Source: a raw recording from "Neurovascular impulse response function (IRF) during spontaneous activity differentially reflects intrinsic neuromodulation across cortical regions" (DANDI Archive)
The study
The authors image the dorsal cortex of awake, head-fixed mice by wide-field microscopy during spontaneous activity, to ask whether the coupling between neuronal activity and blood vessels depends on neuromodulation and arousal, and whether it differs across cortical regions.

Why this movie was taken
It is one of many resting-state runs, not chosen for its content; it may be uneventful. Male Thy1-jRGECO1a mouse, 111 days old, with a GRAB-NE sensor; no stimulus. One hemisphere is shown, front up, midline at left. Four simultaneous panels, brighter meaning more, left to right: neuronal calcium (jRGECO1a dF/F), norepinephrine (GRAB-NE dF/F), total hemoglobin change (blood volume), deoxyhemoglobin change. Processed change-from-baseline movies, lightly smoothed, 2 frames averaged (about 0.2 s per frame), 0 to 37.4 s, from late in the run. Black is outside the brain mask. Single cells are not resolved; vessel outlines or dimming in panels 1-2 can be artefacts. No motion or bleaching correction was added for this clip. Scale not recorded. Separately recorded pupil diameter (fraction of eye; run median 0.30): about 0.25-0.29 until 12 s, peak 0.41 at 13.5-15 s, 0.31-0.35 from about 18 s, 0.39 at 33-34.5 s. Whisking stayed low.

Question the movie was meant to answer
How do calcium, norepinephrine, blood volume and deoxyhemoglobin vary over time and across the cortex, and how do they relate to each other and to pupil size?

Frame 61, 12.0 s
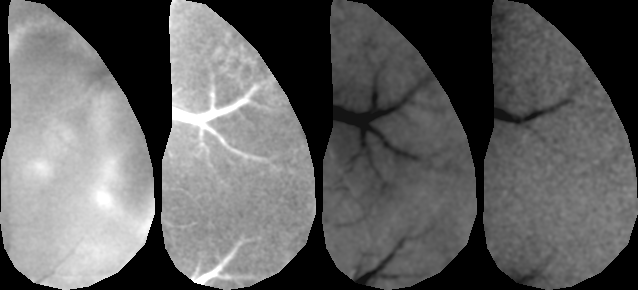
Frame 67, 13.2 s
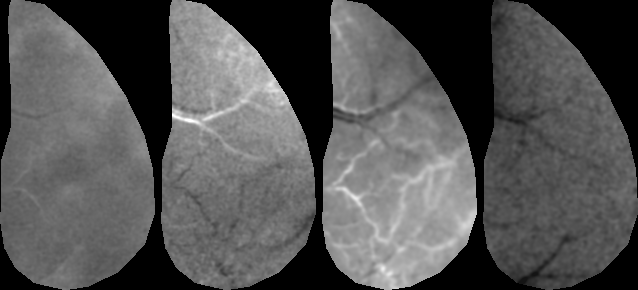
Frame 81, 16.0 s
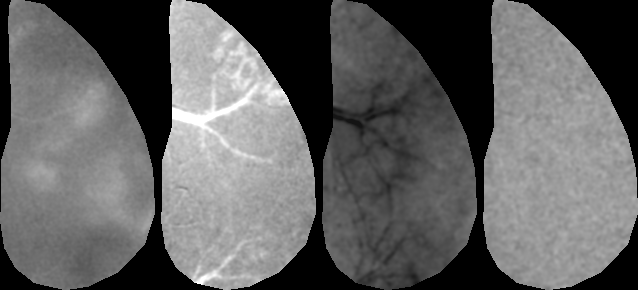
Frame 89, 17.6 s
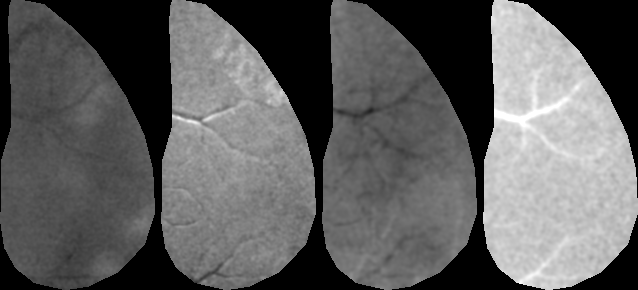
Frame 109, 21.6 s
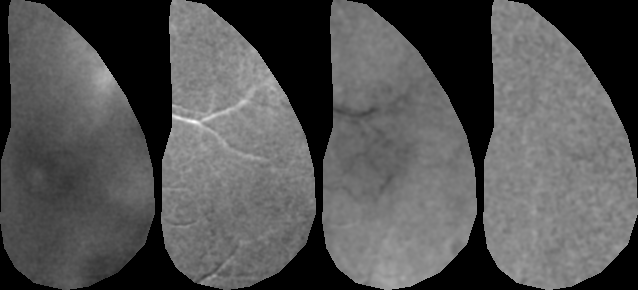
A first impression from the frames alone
Two arousals with similar mean calcium produce very different arterial dilation, weaker when GRAB-NE is raised. Frames: both pupil-linked activations raise calcium broadly. The first dilates arteries modestly, mostly behind the large vein, and volume is back in a trough by 16.0 s. The second fills nearly the whole arterial tree to the top of the display at 34.0-35.2 s. My earlier measurements gave tissue volume peaks of about 1 versus 3.5 micromolar at similar mean calcium. GRAB-NE at matched volume was clearly raised only around the first. Known: norepinephrine can constrict cortical vessels. Inference: the norepinephrine level may set the gain or sign of coupling, so calcium alone would not predict flow. Alternatives are the different calcium map (central cortex recruited in the second), the starting state, or the sensor's residual blood signal.

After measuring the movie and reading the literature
Similar activity bursts, about twofold different blood volume
In one mouse, two bursts of brain activity of similar size (2 of 2 in this clip) were followed by blood-volume rises differing about twofold, and a norepinephrine sensor rose before the smaller one; whether norepinephrine caused the difference was not tested here, though the source study concludes this in general.

When cortex becomes active its arteries normally widen. This clip, from one mouse, holds two pupil-linked bursts of widespread calcium activity. The first reader said the second opened the arteries far more although calcium was alike, perhaps because norepinephrine was high only in the first.

What could not be shown comes first. No receptor was blocked, so cause is untested. Calcium plus norepinephrine did not predict the second event when it was held out (0.13 vs 2.14 uM). Tile by tile, the norepinephrine difference did not follow the volume difference (r = -0.16), whereas the calcium difference did (r = 0.87). Of three other norepinephrine movies with an event pair, one agrees, one contradicts and one is near zero or mixed; nine pooled events are not significant.

The contrast itself is real, for 2 events. Calcium area was 10.96 and 9.44 %.s. Tissue blood volume rose about 2.0 and 4.2 uM, a ratio of 1.95-2.19 across 5 baselines. The quoted 1 versus 3.5 used raw peaks. Arteries, redrawn from the first event to avoid bias, rose 4.05 and at least 6.78 uM. Deoxyhemoglobin fell equally, so 'volume' is the right word, not 'flow'. Averaging, smoothing and clipping treat both events alike; clipping only hides some of the second arterial peak and 3% of its calcium pixels.

Local calcium does not account for it: volume rose more in event 2 in 87 of 87 tiles that had less calcium. Spread from the active centre is not visible as a delay. A systemic pressure or heart-rate change would fit and was not recorded.

The sensor panel dims where arteries swell (r = -0.91), so dark vessels at 33-35 s are not falling norepinephrine. Yet before dilation the sensor was above all 107 quiet windows in event 1 at all five correction slopes, and in 4 of 4 regions; before event 2 it was ordinary in 4 of 4 (slope 0.43). During the second dilation the answer depends on the slope. So a norepinephrine excess at the start of event 1 is supported; that it weakened dilation is inferred, at about 0.45.

The dataset's own abstract already says that calcium alone fails at high norepinephrine and large pupil, that adding norepinephrine restores prediction, and that vasoconstriction is involved. The full paper was not found. The nearest paper opened, PMC10923894, found mixed effects of noradrenergic ablation on stimulus-evoked dilation. What remains new is one illustrative pair of events and its equal deoxyhemoglobin fall, which is too little for a finding.

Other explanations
1. Different calcium map. Local form rejected: 87/87 tiles with less calcium still gained more volume. Spread from the strongly active centre: the tile-wise calcium difference does track the volume difference (r = 0.87), which favours a spatial contribution; but volume reached half-rise at 33.2-33.4 s in 4 of 4 regions, centre not earlier than front or posterior, so there is no sign of slow conduction at 0.2 s resolution. About 0.15.

2. Systemic change (blood pressure, heart rate, body movement): fits the near-simultaneous, hemisphere-wide rise of event 2. Not recorded for this clip; whisking only 0.06-0.07 vs 0.04. About 0.2, untestable.

3. Vasomotion or starting volume: quiet SD 0.6 uM, maximum 0.77 uM; starting volumes differ by 0.24 uM. Can add, hardly suffices. About 0.1.

4. NE difference is a blood or optical artefact: fails to explain the early excess at slopes 0-1.0, and the deoxyhemoglobin drops were equal. The correction slope varies across movies (-0.2 to -0.99), so not closed. About 0.15.

5. Nonlinear coupling, or vasoactive neurons not reported by a Thy1 sensor; two bursts versus one. Untested. About 0.1.

Figures overlap.

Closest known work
Nearest: the source study's abstract in the DANDI 001211 record (opened; paper not found). Same recordings and conclusion; it is a dataset-wide regression. Left as new: only a single two-event illustration, with equal deoxyhemoglobin falls.
PMC10923894 (passages opened), nearest opened paper: awake mice, whisker stimulation; ablating noradrenergic neurons attenuated hyperemia in some mice and augmented it in others. Same: NE alters coupling. Differs: evoked, ablation, no NE readout, mixed sign.
PMC11177117 (passages opened): four-channel widefield design with jRGECO1a and a green GRAB sensor; says its correction compensates for darkening as hemoglobin rises. Differs: ACh sensor, methods paper.
PMC7758068 (abstract; opened for a word search that found no norepinephrine, noradrenergic or locus coeruleus passage): arousal state, through sleep, changes blood volume and coupling.
PMC5105162 (abstract only): rapid pupil dilation follows noradrenergic axon activity; no vessels.

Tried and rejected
AGAINST THE READING:
- Held-out event 2 not predicted by calcium plus NE.
- Tile-wise NE vs volume difference r = -0.16, while calcium vs volume difference r = 0.87.
- rec_16123979 opposite in 15 of 15 settings; rec_16124012 differences near zero in short windows and mixed in sign of agreement. rec_16124026 agrees in 15 of 15, but peak volumes were equal (0.10, 0.12 uM), so the 'gain' difference comes from starting volume.
- Pooled 9 events: Spearman gain vs NE rise -0.53 (p = 0.14) raw, -0.18 (p = 0.64) at slope 0.43, -0.05 (p = 0.90) at 0.9; without the main movie -0.25 to -0.43, p > 0.3.
- NE during event-2 dilation is raised at slopes of 0.6 or more.

UNINFORMATIVE: calcium kernel trained on quiet periods predicts no rise in either event (-0.85, -0.97 uM). ACh-movie vessel slope has the opposite sign (+0.32).

ARTEFACTS: raw NE dimming at 33-35 s rejected as norepinephrine. Image-shift estimates were mostly below 0.5 px, up to 1.3 px in the blood panel; they are unreliable while vessels change contrast (one 3 x 7 px value in the NE panel at 33-35 s was taken as a matching failure), so small motion is not excluded. Tissue means over 20,010 pixels should not depend on it (inference). Two-frame averaging and light smoothing cannot create a twofold difference between events treated alike (inference). The excerpt was drawn from the half of the run where pupil varies most, so the pair is not a random sample. The authors' own baseline and hemoglobin correction could not be checked.

